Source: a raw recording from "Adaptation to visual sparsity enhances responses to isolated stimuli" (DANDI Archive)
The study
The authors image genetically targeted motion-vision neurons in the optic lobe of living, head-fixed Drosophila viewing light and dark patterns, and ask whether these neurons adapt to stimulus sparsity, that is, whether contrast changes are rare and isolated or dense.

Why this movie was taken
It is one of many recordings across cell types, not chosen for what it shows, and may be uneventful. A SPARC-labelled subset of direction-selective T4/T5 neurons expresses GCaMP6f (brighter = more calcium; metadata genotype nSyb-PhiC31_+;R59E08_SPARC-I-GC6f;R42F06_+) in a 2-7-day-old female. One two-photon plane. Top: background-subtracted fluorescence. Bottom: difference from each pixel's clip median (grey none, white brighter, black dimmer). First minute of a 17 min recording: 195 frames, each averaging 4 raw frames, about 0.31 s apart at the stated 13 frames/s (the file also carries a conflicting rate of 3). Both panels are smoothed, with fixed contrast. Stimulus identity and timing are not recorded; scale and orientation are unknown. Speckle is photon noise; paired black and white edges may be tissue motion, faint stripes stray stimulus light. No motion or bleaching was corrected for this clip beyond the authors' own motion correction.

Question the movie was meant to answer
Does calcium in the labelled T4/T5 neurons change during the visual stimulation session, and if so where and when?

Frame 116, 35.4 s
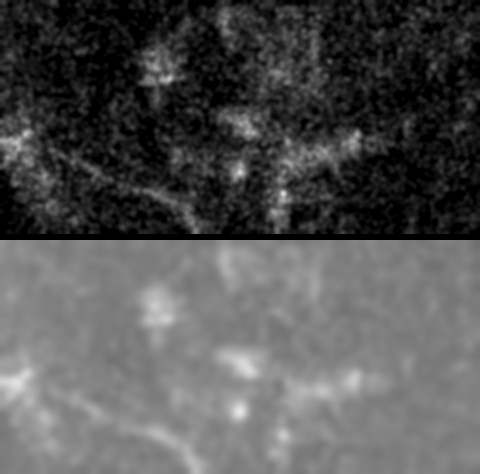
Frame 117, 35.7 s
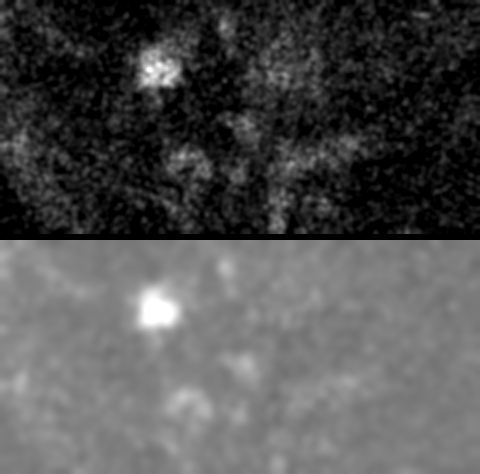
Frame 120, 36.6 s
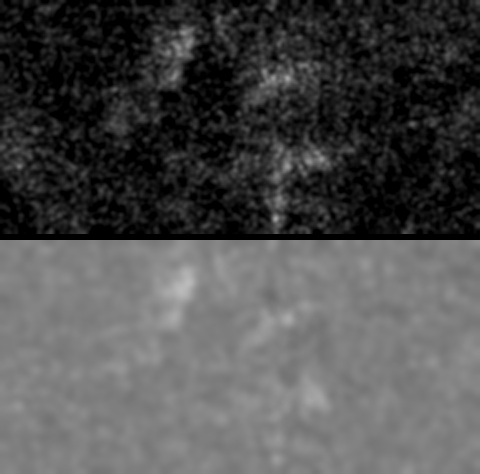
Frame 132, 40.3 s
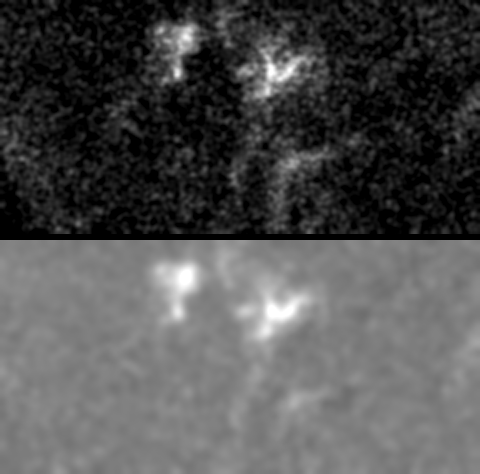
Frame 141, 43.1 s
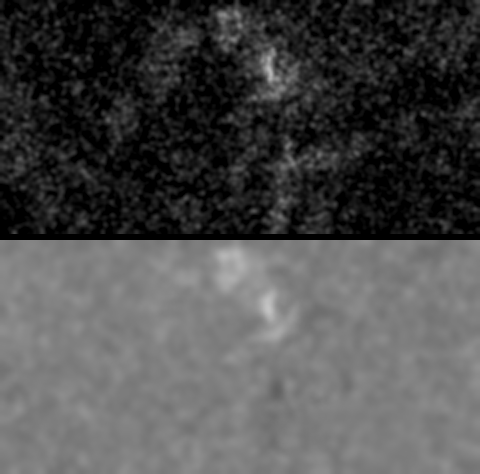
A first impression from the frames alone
Two separated arbors pulse together at irregular intervals between sweeps, while stray light is high and steady. Seen: both pulse near 38.8, 40.3, 42.2 and 44.0 s with a rebound at 40.9 s, and both were active around 13-15 s in the earlier bright period. They are quiet in both low-noise lulls. The notes report a second fly that was largely quiet at this time. Inference: this may not be simple stimulus locking. One possibility is image slip made by the fly itself: Drosophila can move its retinas beneath a fixed head, so a stationary bright pattern could become an intermittent motion stimulus. Small body or brain movements, a flickering pattern or network rhythm are alternatives.

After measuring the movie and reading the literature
Motion neurons flicker together while light stays steady
In one fly, two separate groups of motion-detecting nerve branches brightened and dimmed together about four times at irregular intervals while stray screen light stayed bright and steady, and both were quiet in the dark; this was not seen in the same form in two other flies, and its cause was not tested.

First, what could not be tested. The tests that would decide the cause (stimulus log, eye or body video, repeats of the same stimulus later in the 17 min) cannot be run here. The pulses are seen; their cause is not.

T4 and T5 neurons should fire when an edge crosses their small receptive field and rest in a still scene. Many labelled neurites in this fly do so, with single brief responses as stray screen light rises or falls. Stray light follows a cycle of about 24 s, and a second fly shows the same course (r=0.96). Inference: edges sweep the screen.

A minority behave differently. At 37-45 s, with stray light high and flat, the central arbor and the upper cluster pulse together: 4 of 5 central peaks have a partner within one frame, a count that is not significant alone (p=0.08). The continuous measure is stronger, r=0.71 at zero lag, p=0.0008; it is weaker in the earlier bright period (0.41, p=0.03; 2 of 4 peaks) and absent in three dark lulls. In-plane shift and stray light do not predict the pulses. The pair is not exclusive: a left cluster also peaks beside 4 of 5, while two other regions fluctuate out of step. Each of the pair also fires without the other.

Is it simple stimulus locking? The synchronous pulses appear in 1 of 3 T4/T5 flies. The second fly, under the same light course, has two raised clusters but no block following the pulses beyond chance at zero lag. That favours a fly-specific cause, but labelled cells and receptive fields differ between flies. Cycle-to-cycle locking is not shown in 4 of 5 regions; one tuft gives p=0.02 uncorrected, which goes against the reading. The third fly is a warning: its cells pulse at about 0.95 Hz while stray light is roughly flat, so flat stray light cannot prove a still picture. That period is dimmer than the plateau here.

Processing could not create the pulses, but averaging four raw frames could alter their spacing: a 2-2.5 Hz rhythm would appear at 1.25-0.75 Hz. A faint tissue region follows the central arbor (r=0.53) at tiny amplitude, so a small focus component is possible.

The nearest opened paper, PMC10103069, shows retinal saccades driving downstream motion cells before a stationary grating. New here is only a description in one fly's T4/T5 arbors. I put direct stimulus drive at about 35%, ongoing circuit or state fluctuation at 30%, eye or body slip at 25%, artefact at 10%. The source text was not reachable; its abstract does not mention this.

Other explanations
1. Direct stimulus drive (texture, flicker, or a slow pattern crossing these receptive fields): about 35%. For: no log; flat stray light can hide a pattern; C shows weak cycle locking; different flies have different labelled cells and receptive fields. Against: irregular intervals of 0.9-1.8 s; absent in 882 under the same light course; plateau is the brightest level seen.
2. Self-generated image slip (retina, head, body): about 25%. For: light-dependent, irregular, fly-specific; retinal saccades activate downstream motion cells (PMC10103069). Against: no eye record; C and E are out of step and other arbors silent; needs stationary contrast in a field that looks uniformly bright.
3. Light-dependent network or state fluctuation: about 30%. For: fluctuating plateau signals in two 882 components. Against: nothing independent measured.
4. Artefact (axial focus, averaging): about 10%. Axial focus: most inactive structures do not follow A (stalk 0.33, branch 0.13, lower right 0.30, right tissue -0.10), but faint left tissue does (r=0.53) at a tiny amplitude (hp sd 3.6 against 2.9 in a lull). A small common component is therefore possible, far too small to make the pulses.
5. Same neurons seen twice: may explain part of A-B synchrony; not all, as each fires without the other. Compatible with 1-3.

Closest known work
Nearest opened: PMC10103069 (opened in parts). Head-fixed Drosophila make small retinal saccades before a stationary scene, and HS and VS cells respond in voltage, sometimes near full range (text; caption of Extended Data Fig. 8). Same: intermittent activity in the motion pathway without stimulus motion. Differs: downstream cells, stationary grating, tracked retina. Left as new: only the description of irregular, partly synchronous calcium pulses in a few T4/T5 arbors in one fly while stray light is flat; the link to eye movement is untested.
PMC4126468 (opened in parts): review of fly retinal micro-movements; suggests recording motion cells with eye-muscle activity. No T4/T5 data in passages read.
PMC8371135 (opened in parts): Tm9 is luminance-sensitive with sustained responses and its responses correlate with T5. A possible route for light-dependent T5 activity; no such pulses in passages read.
PMC5582866 (abstract only): T4/T5 direction tuning.

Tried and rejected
In-plane tissue motion. Frame-to-frame stray light. Photon noise. Axial focus as main cause (left tissue r=0.53 but tiny). Cycle-to-cycle locking: not shown in 4 of 5 regions, C p=0.02 uncorrected. Common timing with 882: zero-lag maximum 0.56 is at chance (p=0.75); lagged maxima up to 0.67 not tested. A and B as one signal. A single clean rhythm: broad spectrum with bumps near 0.5 and 0.9-1 Hz from about 7 s of data. A rule that plateau-active arbors are OFF-edge responders: not clear.
Processing: cropping, smoothing and background subtraction could not make local, synchronous, light-period-only pulses of this size. Four-frame averaging could change their rhythm: a 2-2.5 Hz signal keeps 0.50-0.29 of its amplitude and would appear at 1.25-0.75 Hz, so the irregular spacing may be partly sampling. The one-minute excerpt hides later repeats.

